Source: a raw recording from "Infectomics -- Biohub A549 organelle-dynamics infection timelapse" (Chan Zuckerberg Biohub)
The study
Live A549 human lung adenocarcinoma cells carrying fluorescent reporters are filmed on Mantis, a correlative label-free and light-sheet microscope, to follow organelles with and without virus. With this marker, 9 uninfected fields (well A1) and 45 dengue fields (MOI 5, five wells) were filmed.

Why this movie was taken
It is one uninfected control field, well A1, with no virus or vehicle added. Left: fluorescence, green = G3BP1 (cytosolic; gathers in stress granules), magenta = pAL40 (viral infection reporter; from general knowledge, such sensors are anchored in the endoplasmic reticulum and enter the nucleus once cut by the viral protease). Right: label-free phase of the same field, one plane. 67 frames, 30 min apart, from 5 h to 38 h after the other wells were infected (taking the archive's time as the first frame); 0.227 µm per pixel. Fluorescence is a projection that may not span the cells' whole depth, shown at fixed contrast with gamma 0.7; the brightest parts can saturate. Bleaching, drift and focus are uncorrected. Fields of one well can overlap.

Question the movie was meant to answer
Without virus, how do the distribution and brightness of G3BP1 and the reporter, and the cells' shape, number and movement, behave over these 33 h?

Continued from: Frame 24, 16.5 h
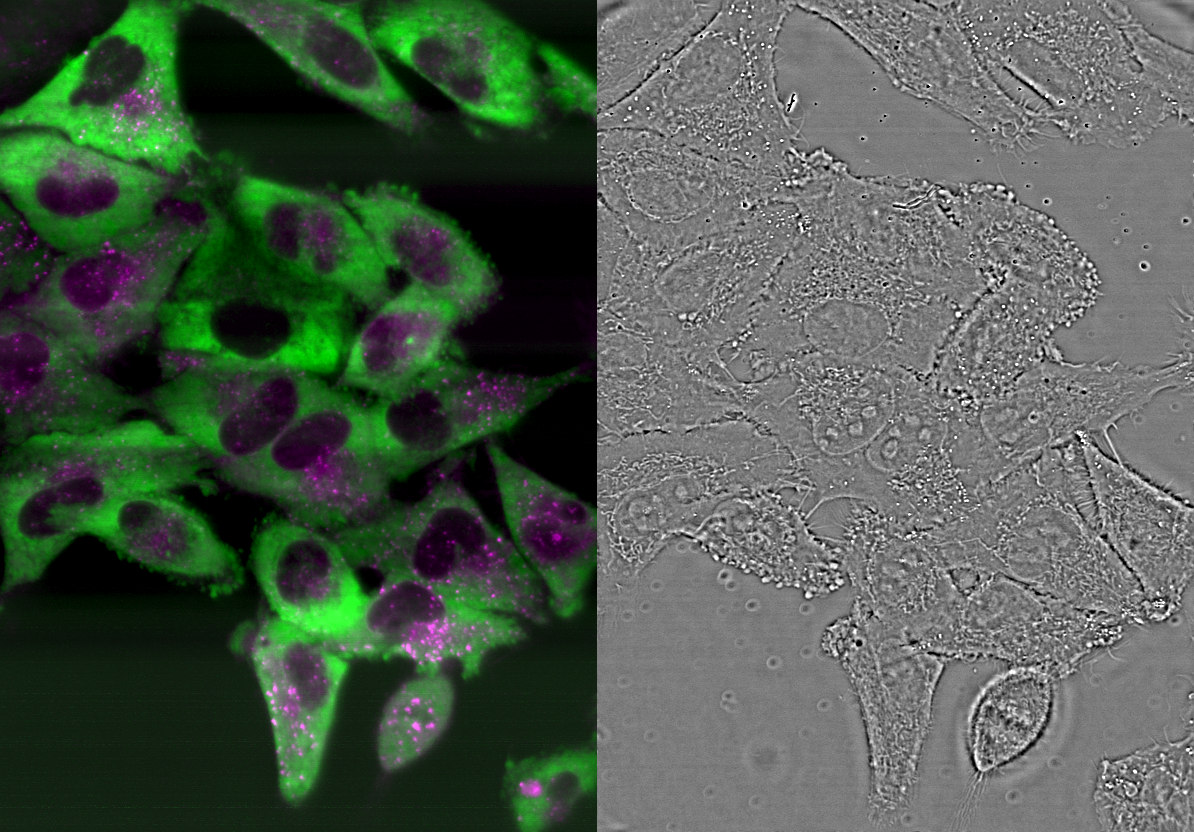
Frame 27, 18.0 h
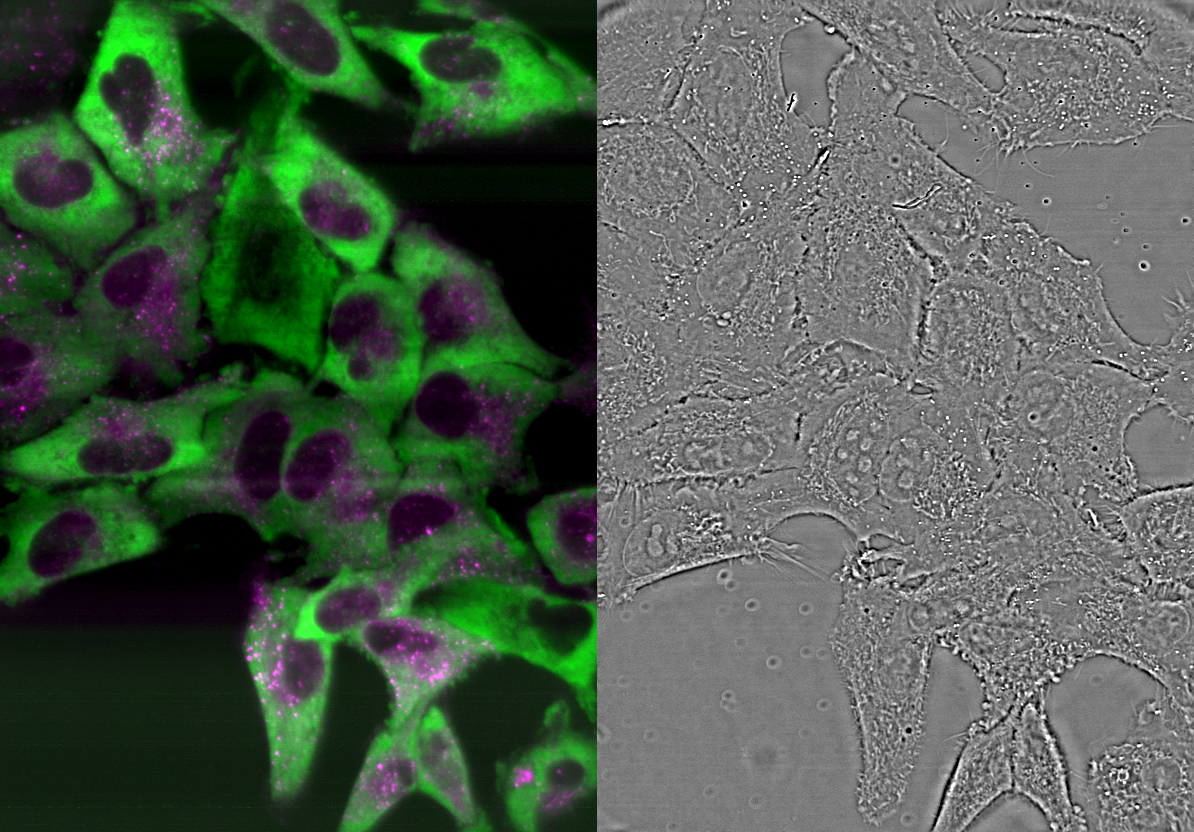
The contracted oval cell has completed mitosis, ruling out the detachment or death left open at 16.5 h. By 17.0 h two rounded, refractile lobes meet at a narrow neck, as expected in cytokinesis. By 18.0 h both daughters have spread into adjoining spindles with nuclei that again exclude most G3BP1, and reporter puncta look denser in one, possibly from uneven inheritance. Neither shows convincing nuclear filling, a second division here that does not mimic cleavage.

The large G3BP1-rich, reporter-poor cell, once isolated and then hemmed in, finds the remaining free side and drives a bleb-covered front into open space from 17.0 h. By 18.0 h it has reached the upper cells and that front is smooth. The same cell has now blebbed when free, smoothed when enclosed, blebbed on its one free edge and smoothed on new contact, which strengthens the link between contact and bleb loss. Its nucleus fades beneath diffuse G3BP1 without rounding, so overlying cytoplasm is likely.

Another G3BP1-rich cell enters from the right, blebbing first and then wedging smoothly into the lower group. The small G3BP1 spot is no longer evident at 17.0 h; it either dispersed or left the imaged depth. No clear stress granules form.

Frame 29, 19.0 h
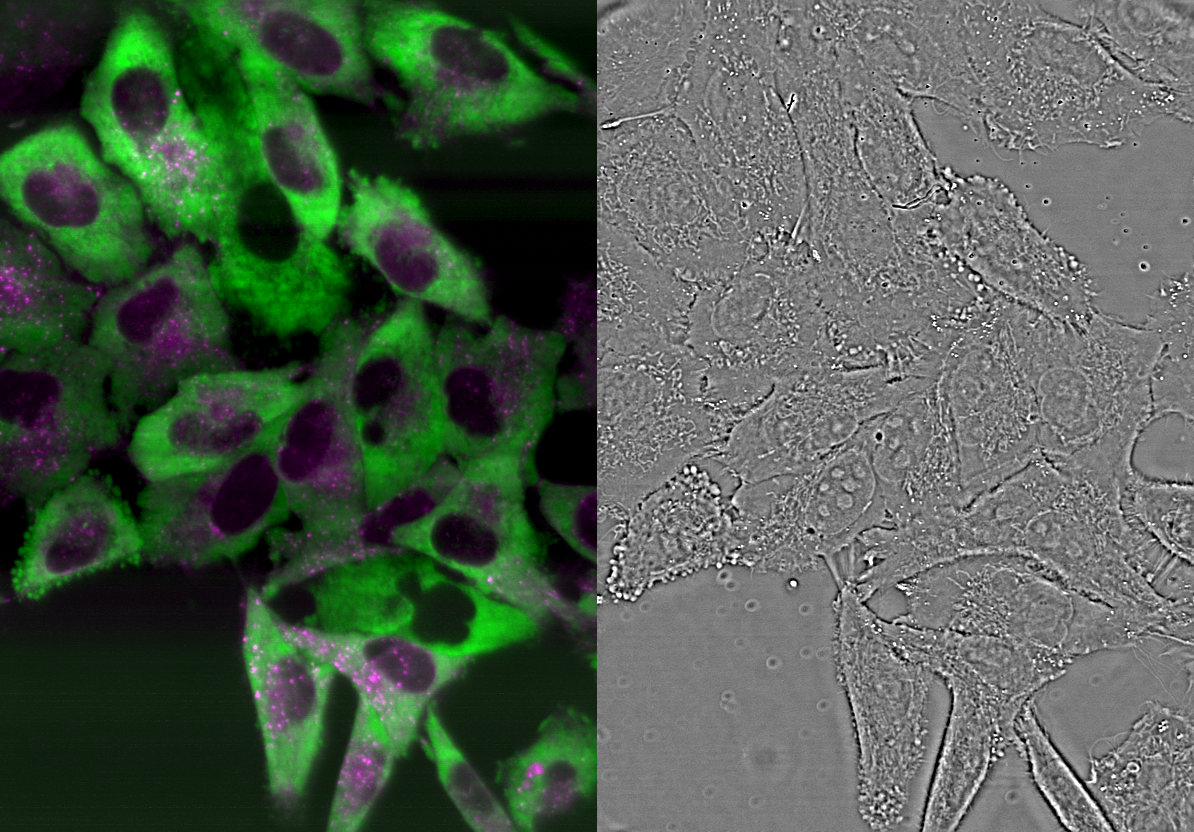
The crowded uninfected cells trade contacts by contracting and respreading. The lower-left cell pulls back from the pair of apposed cells, leaving retraction fibres at 18.5 h, and blebs heavily by 19.0 h. On the right, a cell stretches smoothly at 18.5 h, then shortens and blebs around most of its margin by 19.0 h. Both fit raised cortical tension as adhesion is lost, so bleb suppression by contact remains plausible, though not proven.

A cell in the lower group appears to cross to the right, trailing a G3BP1-bright bulb that disappears as it respreads, so the bulb was probably thick rear cytoplasm. The recent mitotic daughters draw apart, and one keeps the denser reporter puncta, supporting uneven inheritance.

In the large reporter-poor cell the nucleus reappears by 18.5 h, confirming that it never entered mitosis. A round G3BP1-free vacuole beside one of the paired nuclei, refractile in phase at 18.5 h, is gone by 19.0 h; a macropinosome is possible. G3BP1 forms no clear stress granules, and the reporter shows no convincing nuclear filling.

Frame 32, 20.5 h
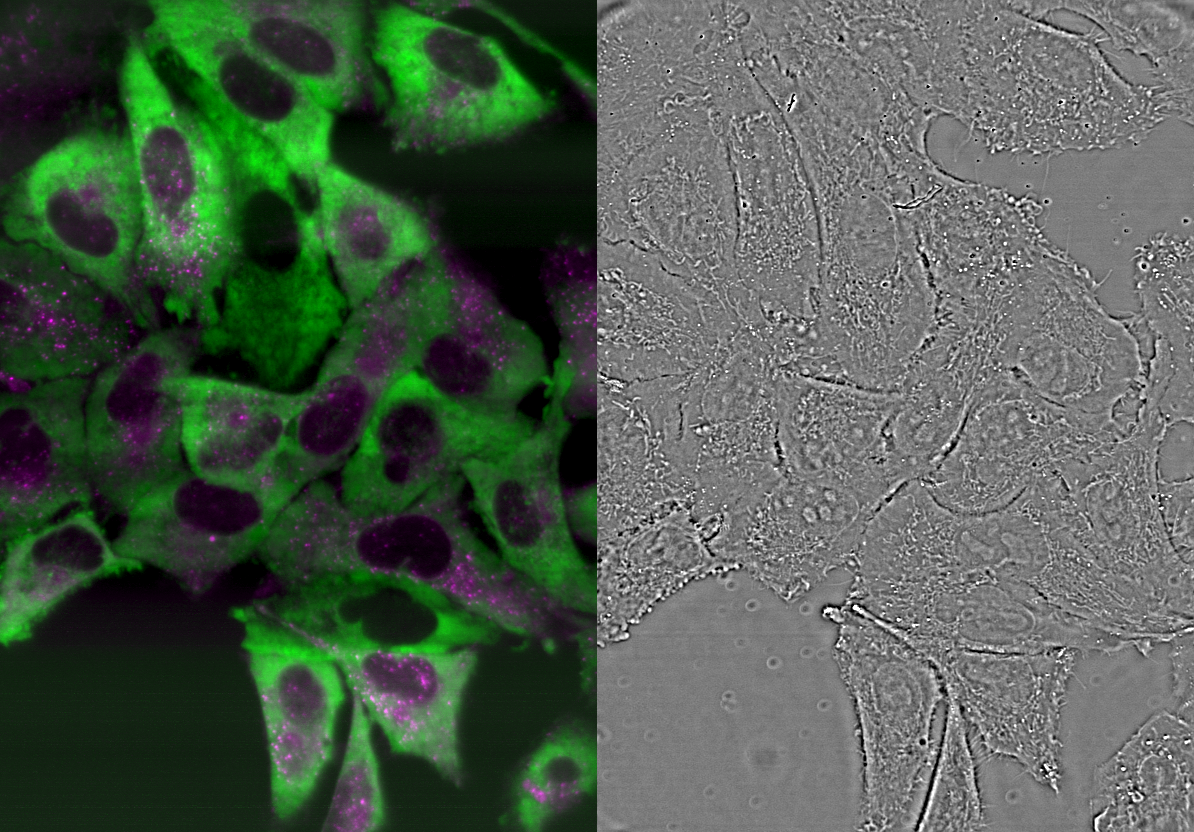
The uninfected cells are knitting into a more continuous sheet, now covering about 85% of the field against about 60% at 5 h, and the heavy blebbing at 19.0 h again proves reversible. The blebbing right-hand cell smooths by 19.5 h and then broadens beside the large reporter-poor cell. The lower-left cell re-forms contact through fine bridges at 19.5 h and has lost most of its blebs by 20.0 h, arguing against injury. A central cell pushes a broad process up into the space between them, and the lower group joins the cells above; renewed adhesion and lamellar spreading probably drive both.

In the reporter-rich upper-left cell, the nucleus moves down toward its puncta cluster while the lower edge extends. By 20.5 h puncta and some G3BP1 overlie that nucleus, so covering cytoplasm explains the signal better than cleavage.

One central cell keeps a small round G3BP1-free body beside its nucleus. It is the former triangular cell, in which this body has been visible since about 11 h, so a nuclear lobe or micronucleus is much likelier than a transient vacuole. No clear stress granules or new mitosis appear.

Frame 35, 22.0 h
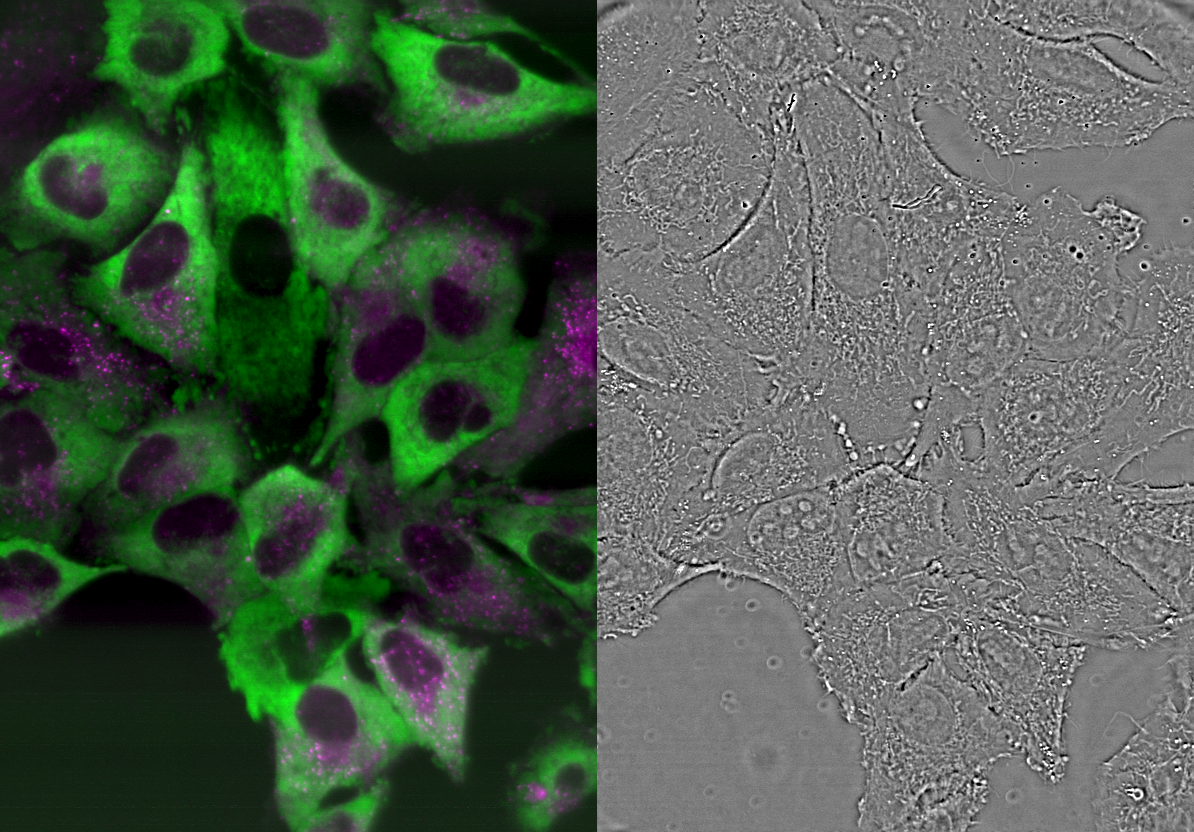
The uninfected cells remodel their sheet by exchanging places, without evident stress. The central cell lets go of its upper position, narrows by 21.5 h and settles lower down by 22.0 h. The large reporter-poor cell elongates into the vacated space, probably as a thin lamella: phase shows cell surface beyond its bright cytoplasm, while G3BP1 there is faint. The G3BP1 dots along that front at 21.5–22.0 h match refractile beads at the margin, so small blebs or retraction remnants are likelier than stress granules. Above it, two closely apposed cells separate, and a right-hand neighbour extends upward into the opening.

In the reporter-rich upper-left cell, puncta lie mostly below the nucleus again by 22.0 h, supporting overlying signal rather than cleavage. The small body beside the central nucleus shifts around it, consistent with nuclear rotation or a mobile micronucleus. At the bottom, two cells separate across fibres at 21.0 h and rejoin by 21.5 h. No new mitosis is evident.

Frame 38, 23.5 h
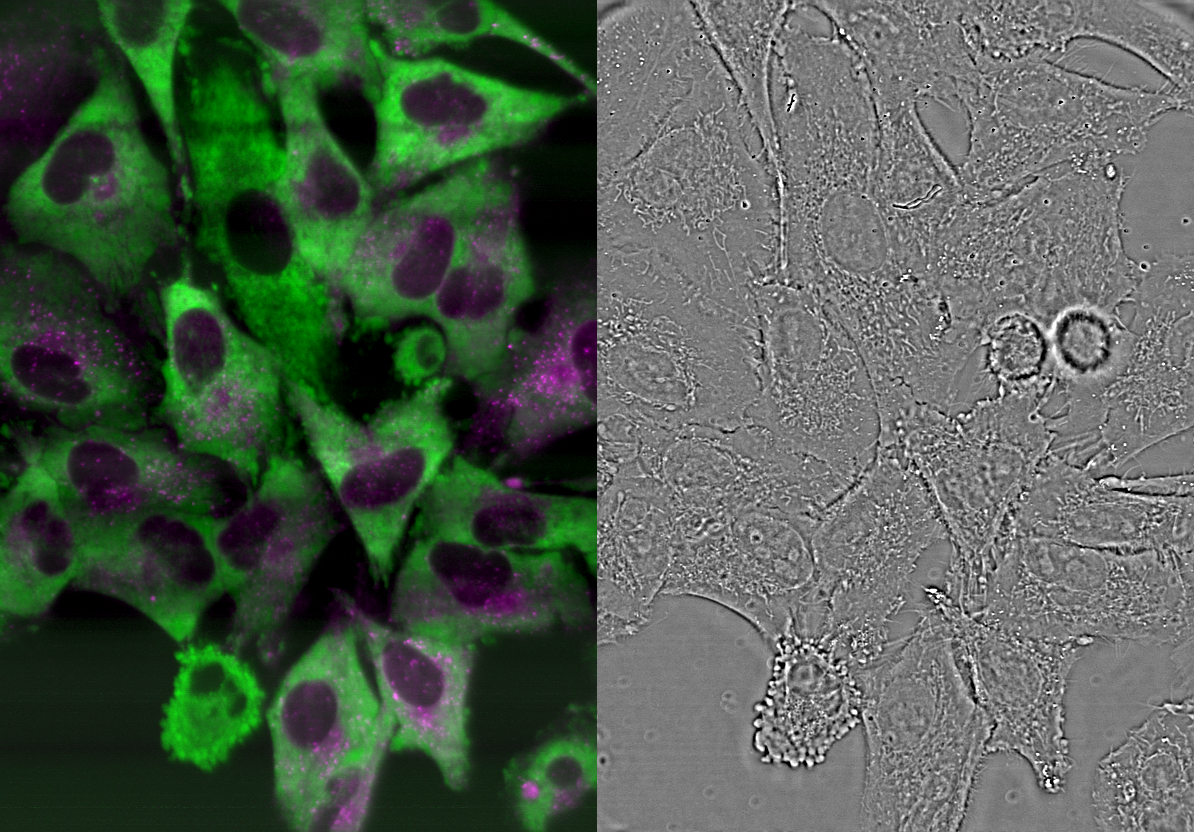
The central cell with the small body beside its nucleus appears to divide, the third likely mitosis here. It is still spread at 22.5 h. By 23.0 h it has rounded, with a strong phase halo, fibres at its edge and G3BP1 over most of its former nuclear area, as expected after envelope breakdown. By 23.5 h two refractile bodies touch. One blebs and has a G3BP1-poor centre, probably a re-forming nucleus; the other is hardly visible in fluorescence, probably because it sits above the imaged depth. Respreading would confirm division. The fate of the possible micronucleus is unclear.

A lower neighbour soon stretches into part of the space left by this rounding.

A G3BP1-rich cell in the lower group elongates downward by 23.0 h, then by 23.5 h contracts into the open area and blebs all round. Its nucleus stays dark, so weakened adhesion and cortical contraction are likelier than mitosis. The reporter-rich triangular cell moves down, trailing a thin tail. G3BP1 forms no clear stress granules, and reporter shows no convincing nuclear filling.

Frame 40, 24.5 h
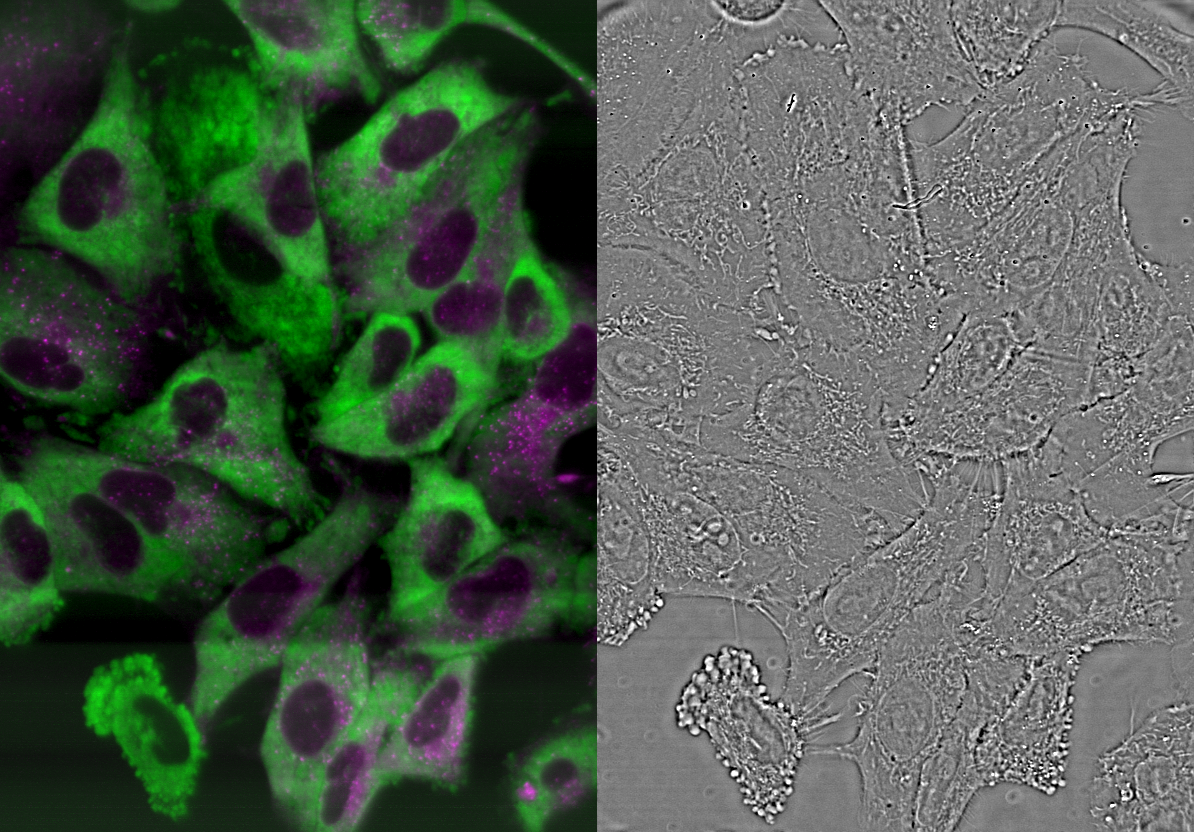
The third division is complete: by 24.0 h both rounded bodies are flattening around G3BP1-free nuclei, and by 24.5 h the daughters stand apart with compact nuclei, as expected after envelope resealing. The daughter nearly invisible at 23.5 h is now bright, supporting height rather than protein loss. No small body is obvious beside either nucleus, so the possible micronucleus may be hidden or reincorporated.

The triangular neighbour moves up against one daughter, withdrawing its tail and leaving retraction fibres; a lower cell elongates into the vacated gap. Above, another cell slides partly across the large reporter-poor cell's nucleus, showing directly how overlapping cytoplasm can hide a nucleus without mitosis.

The detached, blebbing cell stays tethered by fibres and by 24.5 h crowds its blebs on the outer side, its nucleus clear, resembling the earlier contact-linked polarity. The lower reporter-rich cell also blebs at 24.0 h. G3BP1 forms no clear stress granules, and the daughters show no nuclear reporter filling.

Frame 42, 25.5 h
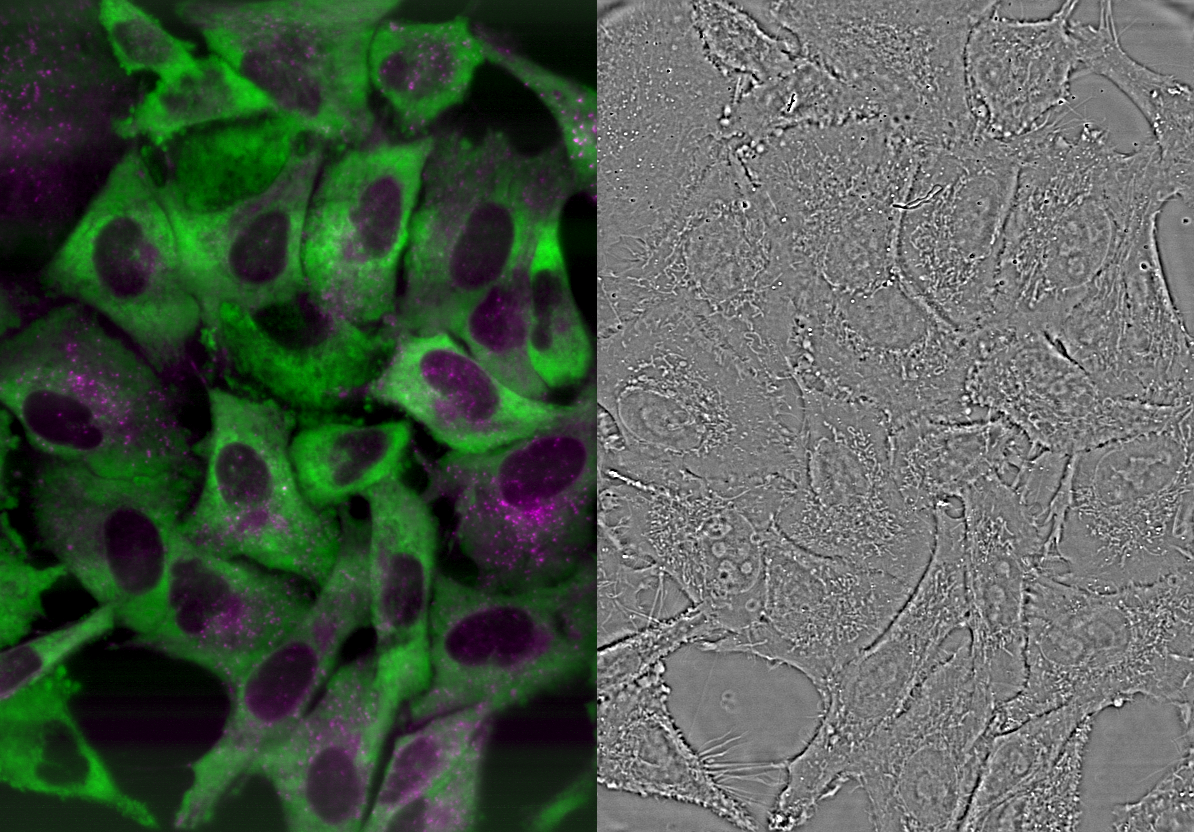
The detached G3BP1-rich cell continues to move away from the group it left, then spreads. At 25.0 h its blebs point outward and fibres trail behind it. By 25.5 h it is a broad triangle with a clear nucleus and few blebs, consistent with adhesion relieving cortical tension and further evidence against injury. All cells also shift together by about 15 µm in this hour; other fields shift in the same way, so that shared part is stage movement, not migration.

The third mitosis's daughters diverge. The reporter-poor one slips below the reporter-rich neighbour, which extends sideways into the gap; the other stretches into a narrow strip with a lobed or fragmented-looking nucleus, perhaps the possible micronucleus resurfacing.

The two apposed nuclei that had travelled together draw apart, and their surrounding cytoplasm differs in reporter, as expected of two separate cells.

At the upper edge, a rounded refractile cell at 24.5 h gives way to a blebbing mass at 25.0 h and two small, partly blebbing cells at 25.5 h. Division would explain this sequence, but no furrow was seen and the shift changes what lies in view. G3BP1 forms no clear stress granules, and reporter shows no convincing nuclear filling.

